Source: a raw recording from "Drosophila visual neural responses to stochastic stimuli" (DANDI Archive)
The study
The authors alter ion channel expression in single neuron types of the Drosophila motion-detection circuit and ask how the timing of signals in those cells relates to the speed tuning of motion detection. Direction-selective T4 cells receive excitation from Mi1 and Tm3, and inhibition from Mi4 and the amacrine cell CT1.

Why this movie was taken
It is one of many recordings of Mi1 neurons under different genetic manipulations, collected while flies viewed visual stimuli. This living female fly carries RNAi against the potassium channel slowpoke in Mi1. Mi1 neurons express GCaMP6f (brighter when calcium rises), imaged by two-photon microscopy at 930 nm in the optic lobe. One greyscale panel; no structures are labelled. The clip is an excerpt, raw frames 7241-8020 of 11577, with 4 averaged per frame: 195 frames over 0-59.69 s, about 0.31 s apart, assuming 13 Hz (the series header says 3 Hz, taken to be an error). Averaging hides faster changes. Spatial scale and the stimulus during the clip are not recorded. Frames appear already motion-corrected, so black margins and jumps can occur; bleaching is uncorrected. Horizontal stripes or uniform flicker are probably stray stimulus light. The clip was not chosen for its content and may be uneventful.

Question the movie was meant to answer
How does calcium in Mi1 neurons with slowpoke RNAi behave over time during a visual stimulation session?

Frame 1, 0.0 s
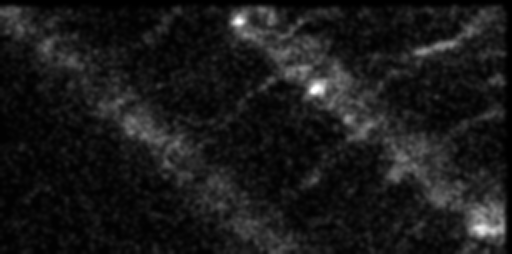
These are Mi1 neurons in the fly's medulla, columnar interneurons repeated once per visual column. Mi1 is known to receive input mainly from lamina neurons L1 and L5, to depolarise to brightening, and to release acetylcholine onto T4 dendrites in the deepest medulla layers. Calcium entering as the membrane depolarises brightens GCaMP6f, so the reporter follows voltage indirectly and slowly. Slowpoke is a calcium-activated potassium channel that normally helps repolarise active membrane; knocking it down could enlarge or prolong Mi1 responses, or be masked by other potassium channels. The experiment asks whether this changes Mi1 timing, and so the speed tuning of T4.

Here Mi1 arbors from many columns merge into two parallel bands, probably two of the layers in which Mi1 branches (M1, M5 and M9-10), though which two is unlabelled. Thin neurites cross between the bands and extend beyond the brighter one, as expected for axons linking layers. Most of both bands is dim and patchy, while two compact spots and a larger patch at the end of the brighter band stand out. These may be varicosities or arbors with high calcium, or simply with more GCaMP6f or better focus; one frame cannot separate these. No response can yet be judged.

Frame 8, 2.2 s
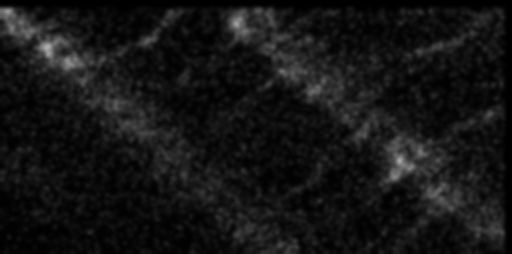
Mi1 calcium is changing column by column. The patch at the end of the brighter band stays high to about 1.2 s, drops sharply by 1.5 s and has sunk into the band by 2.2 s. Nearby neurites and the adjoining arbor keep their place and shape, so a focus shift is unlikely. This settles the earlier doubt: much of that patch's brightness was calcium, not simply high GCaMP6f expression. The compact mid-band spot also fades, mostly after 1.5 s.

As these decline, Mi1 arbors at the far end of the other band brighten from 1.8 s, joined at 2.2 s by a neurite running from them toward the first band. Arbor and neurite rising together suggests one Mi1 cell, or a few neighbours, depolarising.

Probably light rose over those columns and fell over the first, since Mi1 prefers brightening. The fall over roughly half a second mixes membrane repolarisation, calcium clearance and GCaMP6f unbinding, so it cannot by itself reveal a slowpoke effect.

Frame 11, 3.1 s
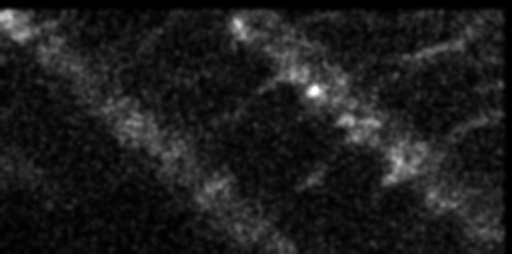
A new group of Mi1 columns has become active while the earlier one recovers. The arbor and neurite in the other band that brightened together around 2.2 s also fade together, both mostly gone by 2.8 s, which supports their belonging to one cell or a few neighbours. Only arbors at the very edge of that band rise again, from 2.8 s.

Then, within one averaged frame, a varicosity midway along the brighter band roughly doubles at 3.1 s, and arbors on both sides of it do the same. It sat faintly in the same place before, so calcium entered an existing structure. Neurite segments between the bands and patches in the other band double too, as if depolarisation reached both layers of several neighbouring cells. The bright cluster further along the band stays about level through this step, and the dark tissue hardly changes, arguing against stray light or a shift of the whole field.

Probably light has now increased over these columns. Fast rises and sub-second recoveries show that these knockdown cells still repolarise, but without controls they cannot show whether slowpoke loss slows them.

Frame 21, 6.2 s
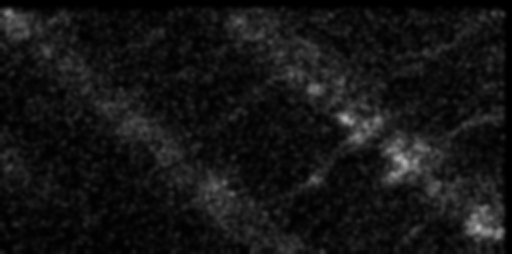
The Mi1 cells are trading activity between columns, and the columns at the end of the brighter band, which fell silent after 1.2 s, are active again. Their arbors are still dim at 5.5 s but form a bright patch by 6.2 s, in what appears to be the same place, so these knockdown cells recover and can be driven again within seconds.

The varicosity that flared at 3.1 s loses much of its signal by 3.7 s and is only faint by 4.0 s, so its calcium clears in under a second. Edge arbors of the other band peak near 4.0 s, collapse by 4.6 s and rebound briefly around 5.2 s. Mid-band arbors that weakened around 4.0-4.6 s partly recover by 6.2 s, with a neurite leading from them toward the other band.

At 6.2 s some columns rise while others fall, which points to local, probably visual, input rather than stray light. Spontaneous activity remains possible without the stimulus record.

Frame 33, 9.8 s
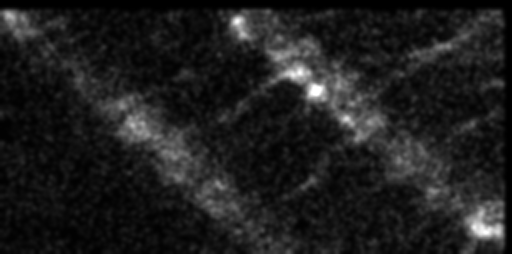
Mi1 columns at the end of the brighter band hold their calcium high while a broad group of mid-band columns goes quiet and then fires together. The end arbors brighten further by 6.8 s and stay bright through 9.8 s, about three seconds. These arbors dropped within half a second earlier, so the plateau more likely reflects sustained or repeated drive than an inability to repolarise. Slowpoke loss could still help prolong it, but that needs controls.

Edge arbors of the other band meanwhile flare near 6.5, 7.7 and 8.9 s and fall back each time. With the flare at 5.2 s, this makes a regular beat of about 1.2 s that the end column does not share, so these cells have their own rhythmic drive or rhythm.

Mid-band arbors dim by 6.8 s and recover only weakly until 9.2 s. By 9.8 s a varicosity, apparently the one that flared at 3.1 s, brightens sharply with its neighbouring arbors. A neurite leading toward the other band, one beyond the brighter band, and mid-band arbors of the other layer rise too, consistent with depolarisation spreading through whole Mi1 cells. The end patch does not step up and the dark tissue stays dark, arguing against stray light. Probably brightening reached several neighbouring columns at once.

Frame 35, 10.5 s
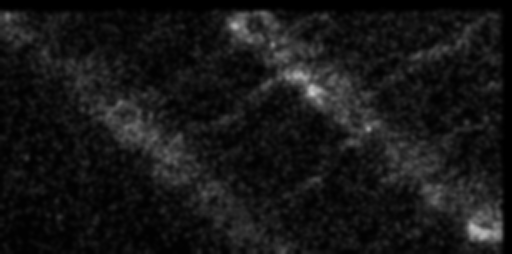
Mi1 signal falls across nearly all visible columns at once, which may be a shared loss of drive or a brief movement of the brain. The smaller varicosity in the mid-band group and some arbors of the other layer weaken first, by 10.2 s, while the main varicosity stays bright. By 10.5 s that varicosity has lost much of its signal, and the end patch, steady for about three seconds, dims as well.

Shared light dimming could end depolarisation in many columns together. The tissue also shifts slightly sideways in this one frame, however, so movement could take some signal away from every column. The ring-like outlines in both layers and the dark cleft in the end patch look new, but the arbors keep their overall layout as well as they do at other equally dim moments, so these details may only reflect the weaker signal and do not establish a change in depth. Because the cause is unsettled, this decay is weaker evidence about repolarisation after slowpoke knockdown than the earlier falls, in which neighbouring columns did not change.

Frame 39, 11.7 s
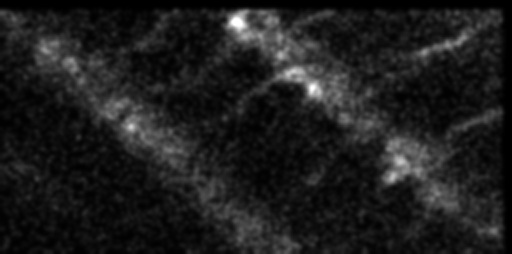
Mi1 activity hands over from the end columns to their inward neighbours. The end patch brightens again at 10.8 s, then falls steeply by 11.1 s and is nearly gone by 11.7 s, ending the plateau that began around 6.2 s. Over the same second, arbors a short way inward along the same band rise from diffuse haze to a sharp, branched cluster by 11.1 s and stay bright. A neurite extending beyond the band near them also brightens, so depolarisation probably spread along these cells' axons.

Opposite changes in neighbouring columns fit a local rise and fall of light. Some arbor outlines still vary, so a small depth shift may contribute. The end patch's rebound suggests its dimming at 10.5 s was partly movement; this later fall is better evidence that even long-active knockdown cells recover within about a second.

The mid-band varicosity also regains signal, peaking around 11.1-11.4 s, and arbors near the far end of the other layer brighten only at 11.7 s.

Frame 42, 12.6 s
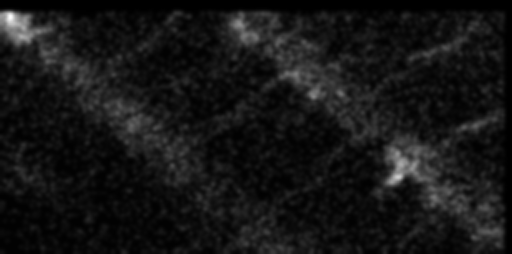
Mi1 activity is declining across the mid-band columns, while cells at the far edge of the other band respond again after a pause. The mid-band varicosity dims in steps from 11.7 to 12.6 s, and arbors of the other layer fade over the same period. The upper neurite beyond the brighter band loses its signal in the same steps and is down by about half at 12.3 s. This joint fall is compatible with whole cells repolarising, with no visible lag along the neurite.

Edge arbors of the other band, which had flared about every 1.2 s until 8.9 s, have been weak since 10.2 s. They are faint at 12.0 s, rise at 12.3 s and flare by 12.6 s along with a short attached process, so their beat can be interrupted and restart. The inward cluster in the brighter band stays bright throughout, so neither shared dimming nor stray light explains the pattern; local light changes probably do.

The arbors that brightened at 11.7 s are gone by 12.0 s with altered outlines, so that brief signal may partly reflect movement.

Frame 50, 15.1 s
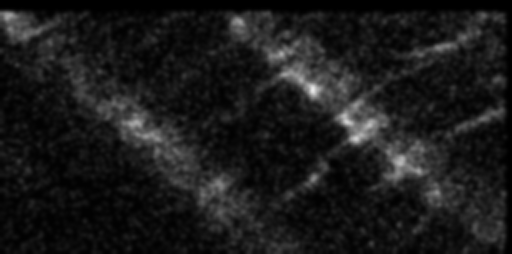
One or a few mid-band Mi1 cells become active along their length. Arbors between the main varicosity and the inward cluster are faint at 12.6 s, begin rising by 14.8 s and are bright at 15.1 s. A neurite crossing toward the other band, a patch in that band near its path and a neurite leaving the brighter band rise with them. This is the clearest sign yet that depolarisation reaches both layers of the same columnar cells, though full continuity is not visible.

Elsewhere, edge arbors of the other band have resumed their beat: after 12.6 s they dip at 13.2 s, flare at 13.5 s, collapse by 14.2 s and flare again at 14.8 s. The end patch brightens at 14.2 s, just as they are low, and mostly clears by 14.8 s. Opposite changes suggest local drive, although movement may contribute to that frame. If the flare is calcium, its rapid loss supports sustained drive behind this patch's earlier three-second plateau, rather than a fixed failure to repolarise after slowpoke knockdown.

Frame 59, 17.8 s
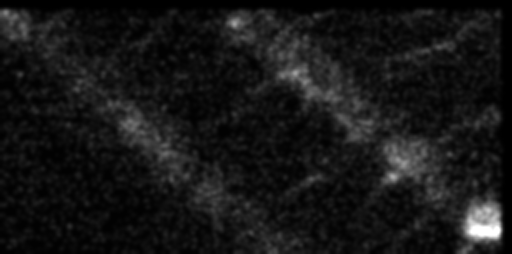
A Mi1 column at the end of the brighter band switches on again, about as strongly as at 6.5 s, while the mid-band cells fall quiet. Its arbors are dim at 17.2 s, have jumped about fourfold by 17.5 s and are intensely bright by 17.8 s, and a neurite just beneath them brightens too, so abrupt local depolarisation is likely. A straight bright stripe along the patch's lower part may be a scanning or registration effect, but the arbors above it rise almost as steeply, so the calcium increase does not depend on the stripe. The brightest part exceeds the recorded range, so its true peak is unknown.

The cells that became active along their length at 15.1 s stay bright to about 16.0 s. Their crossing neurite then weakens by 16.6 s and both are faint by 17.8 s, supporting shared repolarisation. The inward cluster peaks later, near 16.6 s, before fading.

Edge arbors of the other band keep their beat, flaring at 16.0 and 17.2 s, falling in between and again by 17.8 s. These slowpoke-knockdown cells thus recover and respond again in about a second, probably following local input.

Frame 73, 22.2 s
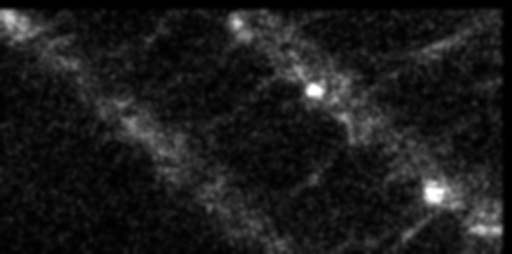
Mi1 activity in the end column is joined, and then outlasted, by its inward neighbour, while the mid-band varicosity recruits again. The end arbors stay high from 17.8 to about 21.8 s, with partial dips near 19.7 and 20.6 s, then drop by 22.2 s. This second plateau of several seconds again ends quickly, so sustained or repeated drive remains likelier than failed repolarisation after slowpoke knockdown.

The inward cluster fades by about 19.4 s, just before a column between it and the end patch turns on. That column's arbors are weak at 19.4 s, bright by 20.0 s, dip slightly at 20.9-21.5 s and form an intense spot at 22.2 s. It is therefore active for some two seconds together with the end column. A neurite leading from it toward the other band brightens and dims with it, probably the same cell's axon.

The mid-band varicosity becomes bright by 20.3 s and climbs again to 22.2 s. Its neighbouring arbors and crossing neurite are strongest near 20.3-20.6 s, so varicosity and neurite do not follow each other exactly. Edge arbors of the other band flare near 18.5, 19.7, 20.9 and 21.8 s with falls between, keeping roughly their 1.2 s beat and again favouring local input.

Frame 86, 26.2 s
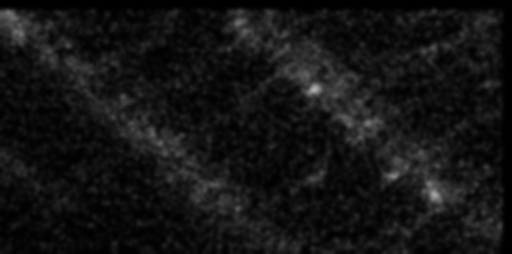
Mi1 activity now winds down gradually across most of the brighter band, rather than passing quickly between columns. The column inward of the end patch keeps high calcium until about 24.3 s, then weakens to a small spot by 26.2 s. Its neurite toward the other band fades alongside it and is faint by about 26 s, supporting its assignment to the same cell. The mid-band varicosity declines from 22.8 s and is modest by 24.0 s, while the neurite beyond the band stays visible until about 24.9 s.

This decline over seconds contrasts with the sub-second recoveries seen earlier, so drive is probably falling slowly or intermittently; it need not mean slowpoke-deficient membrane repolarises slowly. Arbor outlines vary, including a ring beside the fading spot at 24.0 s, so small movements may contribute.

Edge arbors of the other band do not wind down: they flare near 23.1, 24.3 and 25.5-25.8 s and fall in between, as before. A small spot inward of the fading column also appears at 26.2 s, so not every cell is declining together. The end column stays quiet after its last stripe disappears by 22.8 s.

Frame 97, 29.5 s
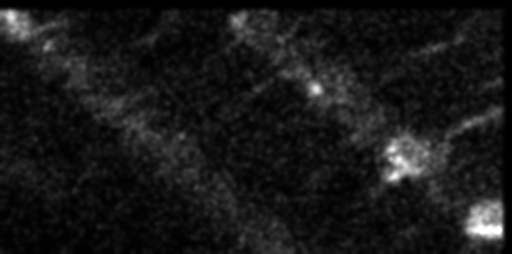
Two Mi1 columns switch on in turn while the one between them falls silent. The end column, quiet since about 22.8 s, is rising by 27.4 s, intensely bright by 27.7 s, and holds a third plateau to 29.5 s. Its straight stripe returns too, following the arbors above it rather than changing on its own, so the rise is real calcium even if the stripe is an imaging effect. The spot in the in-between column fades as this happens and is nearly gone by 28.3 s.

The inward cluster is still faint at 28.9 s, then flares across its branched arbor by 29.2-29.5 s, together with a neurite leaving the band on the side away from the other layer. Their joint rise suggests one columnar cell depolarising along its length. With a quiet column between the two active ones, independent local drive, probably light, is likelier than activity spreading sideways.

Edge arbors of the other band are bright at 26.8, 28.3 and 29.2-29.5 s with dips between, so slowpoke-knockdown cells still recover repeatedly within about a second.

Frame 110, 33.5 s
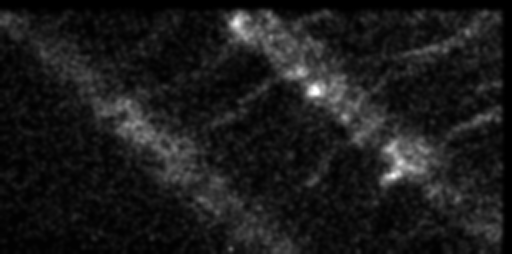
The end Mi1 column finishes its third plateau while its inward neighbour stays active. The end arbors are still bright at 31.7 s but nearly gone by 32.3 s, about four seconds after switching on. Falls near 1.5, 11, 22 and now 32 s suggest a roughly ten-second cycle, so a slow repeating stimulus probably drives this column, although the flare at 14.2 s does not fit. Mid-band columns were also strong near 10-12 and 20-23 s and are again now, so they may follow a similar cycle with different timing.

The inward cluster and its neurite remain bright with only modest dips, so a shared loss of light or focus cannot explain the end column's silence.

Mid-band arbors and the facing part of the other layer rise together at 30.8 s and fade by 31.1 s. The mid-band arbors then rise again near 31.7, 32.6 and 33.5 s, joined most clearly by the other layer at 33.5 s, with crossing neurites visible. This supports shared activity in columnar cells. Edge arbors of the other band flare separately near 30.5, 31.7 and 32.6-32.9 s and are low at 33.5 s, so recovery after slowpoke knockdown remains fast there.

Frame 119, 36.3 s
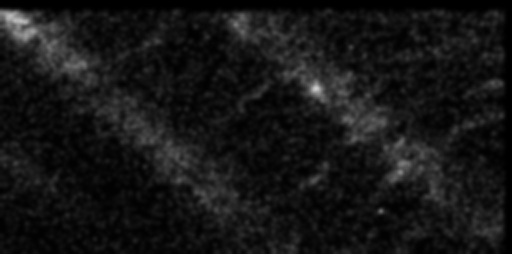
One Mi1 column fires briefly along its length, then its long-active neighbour shuts down. Arbors between the main varicosity and the inward cluster are dim at 34.5 s and flare by 35.1 s, along with the neurite crossing toward the other band and arbors in the facing part of that band. All weaken by 35.7 s. This repeats the joint activation seen at 15.1 s, strengthening the case that these parts belong to the same columnar cell or a few neighbours.

The inward cluster and the neurite beyond it stay bright to 35.7 s, then fall steeply by 36.3 s, ending about six seconds of activity. The varicosity persists and the edge arbors of the other band are bright at 36.3 s, so a shared loss of focus or light is unlikely to be the main cause. Local drive probably ended, and even after this long activation slowpoke-knockdown cells lose most of their calcium signal within about 0.6 s. The inward cluster has not followed the end column's suggested ten-second cycle, so any periodic stimulus is not simply shared.

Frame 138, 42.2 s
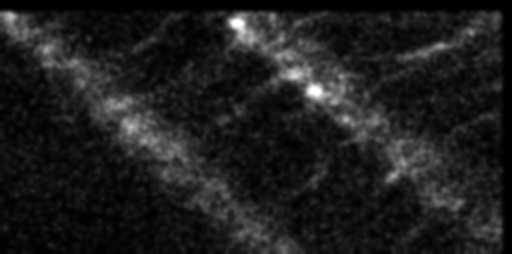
The end Mi1 column completes a fourth plateau, then a broad mid-band group fires twice. The end arbors begin to rise at 37.2 s, are intense by 37.5 s and have gone quiet by 40.3 s. Main onsets near 6.5, 17.5, 27.5 and now 37.5 s strengthen the case for slow periodic drive, probably visual. This plateau is shorter than the last, so its duration is not fixed by the cell's membrane.

By 41.2 s the varicosity, arbors toward the opposite end of the brighter band, a long crossing neurite and the facing part of the other layer have risen. They fall back by 41.8 s, then rise together more strongly within one averaged frame at 42.2 s, joined by the neurite beyond the band. This again supports depolarisation along columnar cells. Edge arbors of the other band show no such step at 42.2 s, so it is not simply a brighter frame.

The inward cluster and its neurite dim together at 38.2 s and return by 38.8 s, then peak again near 39.7 and 41.8 s, when the varicosity is low. Edge arbors of the other band flare at 38.8, 40.0 and 41.2 s and drop between, about 1.2 s apart: slowpoke-knockdown cells there still recover quickly.

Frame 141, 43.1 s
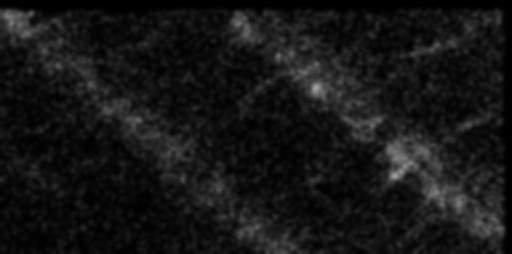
The mid-band Mi1 group that fired around 41-42 s is now recovering in both layers, while the inward column regains a little signal. The main varicosity, the arbors toward the opposite end of that band and the facing part of the other layer dim in steps from 42.5 to 43.1 s, a joint fall that fits shared repolarisation of the same columnar cells. Their crossing neurite weakens over the same frames, still visible at 42.5-42.8 s and faint by 43.1 s, so there is no sign that the axon recovers later than the arbors.

The inward cluster sharpens slightly by 43.1 s, along with the neurite beyond it, and arbors of the end column begin to rise. These increases are small, but they mean a general loss of signal is not the whole explanation; probably light fell over one group while it held or rose over the other. Edge arbors of the other band flare at 42.5 s and weaken by 42.8 s, another fast recovery after slowpoke knockdown.

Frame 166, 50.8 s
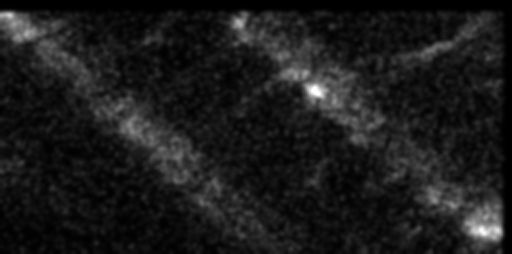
The end Mi1 column fires in two bouts in quick succession, only one of which is near the ten-second cycle suggested earlier. Its arbors are dim at 43.1 s, intense by 43.4 s, fluctuate until about 45.2 s and are back in the band by 46.8 s. They rise again at 49.2-49.5 s, fall almost to rest by 50.5 s and rebound at 50.8 s. The bout at 49 s comes about twelve seconds after the previous plateau began, while the one at 43.4 s is extra, so any slow repeating drive must contain other events, or spontaneous activity adds to it.

The main varicosity and the neurite beyond the band brighten together at 44.3 s, decline by 46.8 s and are strong again at 50.8 s, suggesting shared depolarisation, possibly of one cell. That last rise doubles the varicosity in one averaged frame. It is still weak at 49.5 s while the end column is intense, so the two columns are not simply driven together. The inward cluster is generally weaker than at 44.3 s but flares briefly with its neurite at 49.8 s.

Edge arbors of the other band flare near 44.6, 45.8, 47.1, 48.3 and 49.5 s, keeping their 1.2 s beat through all this. Slowpoke-knockdown cells thus still reset and respond again within seconds.

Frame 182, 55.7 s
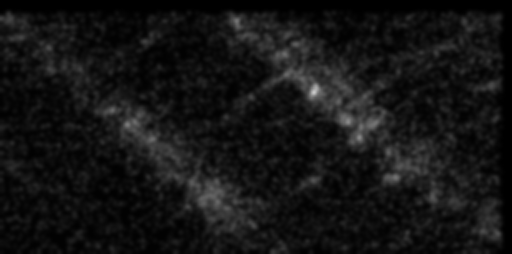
The end Mi1 column finishes its latest plateau while mid-band cells respond on their own schedule. Its arbors dip near 52.0 s but are otherwise intense through 53.8 s, weaken by 54.2 s and are nearly gone by 54.8 s: roughly five seconds of interrupted activity and then a loss of most signal within about a second, again favouring withdrawn drive over failed repolarisation.

The varicosity and much of the mid-band are strong near 51.7 s, dip at 52.3-52.6 s while the end column holds, then rise by 53.2 s. Arbors just inward of the varicosity, a neurite segment between the bands and a patch in the other layer brighten with them, fade by 54.8 s and partly return at 55.7 s. This repeats the grouping seen at 15.1 and 35.1 s, supporting one columnar cell or a few neighbours: across the movie so far these parts rise and fall together far more closely than they follow most other columns. The varicosity itself stays fairly bright to 54.8 s, so it is at least partly separate from them.

Edge arbors of the other band do the opposite, dark at 53.2 s and bright at 53.8-54.2 s, so local, probably visual, input still fits best.

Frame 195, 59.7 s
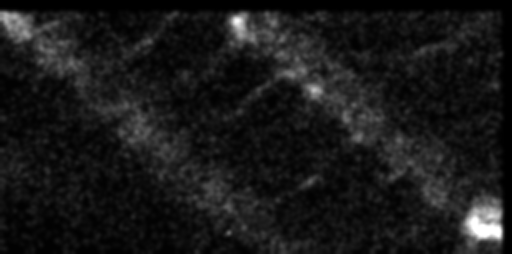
Mi1 activity passes between columns again, ending with the end column's abrupt return. Mid-band arbors in both layers dim by 56.3 s as edge arbors of the other band flare with a neurite nearby. By 56.9 s the pattern reverses, so each group recovers within about 0.6 s. The edge arbors flare again at 57.5 and 58.8 s, completing a beat of about 1.2 s that has run, with interruptions, through the whole clip and that no other part of the field shows strongly.

From 57.2 to 57.8 s the inward cluster, the in-between column and a neurite beyond the band brighten together, then mostly fade by 58.5 s. This joint rise fits depolarisation along neighbouring columnar cells.

The end arbors are still dim at 59.1 s, rising at 59.4 s and intense at 59.7 s. Arbors at the opposite end of that band also peak, having begun rising earlier. With major end-column onsets near 6.5, 17.5, 27.5, 37.5, 49 and 59.5 s, the roughly ten-second rhythm is more regular than chance fluctuations of this slowness would give, even with extra flares at 14 and 43-45 s. Mid-band columns recur at the same interval, but about three seconds later, so a repeating stimulus with local structure is the likeliest driver. Slowpoke-knockdown cells still respond and recover repeatedly, but any altered timing needs controls and the stimulus record.

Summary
Mi1 neurons repeat once per visual column and are known to carry brightening signals to T4. Here their arbors form two medulla layers joined by thin neurites, and GCaMP6f follows their calcium. Activity passed between columns for the whole minute instead of rising and falling together.

The end column of the brighter band was high at 0-1.2 s, then formed plateaus around 6-11, 17.5-22, 27.5-32 and 37.5-40 s. A flare near 14 s, a bout at 43-45 s, an interrupted plateau at 49-54 s and a return at 59.7 s followed. Its inward neighbours kept other schedules, with the inward cluster active from 29.2 to 35.7 s. Mid-band cells flared near 3, 9.8, 15.1, 20-22, 30.8-33.5, 35.1, 42.2, 44, 50.8 and 53.2 s, often with crossing neurites and arbors of the other layer. Edge arbors of the other band beat about every 1.2 s for most of the clip. Two timescales therefore stand out: a roughly ten-second recurrence in the end and mid-band columns, and this faster local beat. Local light changes probably drove much of this, although small movements, as at 10.5 s, may distort single moments, and the end patch often exceeds the recorded range.

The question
The movie answers partly. It describes calcium in slowpoke-knockdown Mi1 cells, but cannot show what the knockdown changes. Calcium rose within one or a few averaged frames, sometimes stayed high for several seconds, and often fell in under a second (1.2-1.5, 3.1-4.0, 35.7-36.3 s). Across the most active spots, falls from three quarters to one quarter of the range took about 0.6 s (middle half 0.6-0.9 s). The same columns responded again within seconds, so these cells can still recover and be redriven.

In single flies with slowpoke overexpression, another slowpoke knockdown or a dominant-negative eag channel, comparable falls took about 0.9 s, so this fly shows no obvious slowing. That comparison is weak: the stimulus during each clip is unrecorded, none is a wild-type control, and 0.31 s averaging and GCaMP6f kinetics hide fast timing. Whether responses are larger, slower or longer than normal remains open, as knockdown strength is also unknown.

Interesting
1. The end and mid-band columns recurred about every ten seconds, with mid-band columns lagging by about three. Columns in other flies of the dataset, with different manipulations, recurred at 10.0-10.2 s, while dark tissue did not do so clearly. A stimulus repeating every ten seconds is therefore likely, with local structure because the columns are out of step; the inward and in-between columns followed it weakly or not at all. Confidence is moderate to high for the recurrence, and moderate for the visual cause. Aligning traces to the stimulus and recording in darkness would test this.

2. Edge arbors of the other band, with a short attached process, beat at about 1.2 s in every third of the clip, rising about threefold without visibly moving, while other columns and the dark tissue showed no comparable beat. No spot measured in the other flies opened had a beat this dominant. Local rhythmic light, an intrinsic oscillation permitted by slowpoke loss, or a faster rhythm slowed by averaging could explain it. Confidence is high for the beat, low for its cause. Unaveraged frames, darkness and more knockdown and control flies would separate these.

3. Mid-band arbors, a crossing neurite and part of the other layer rose together at 15.1, 35.1 and 53.2 s and were tightly correlated throughout (about 0.9, in both halves of the clip), whereas different columns were often only weakly related. The inward cluster and the in-between column each matched one neurite just as closely. They probably each belong to one Mi1 cell or a few neighbours depolarising along their length. Confidence is moderate to high. Sparse labelling with a calcium-insensitive marker and fast volume imaging would decide.

4. Plateaus of two to five seconds often ended within about a second. Sustained or repeated drive fits better than failed repolarisation, though slowpoke loss might prolong them. Confidence is low to moderate. Light steps of different lengths, compared with control RNAi using voltage imaging or patch recording, would separate these.

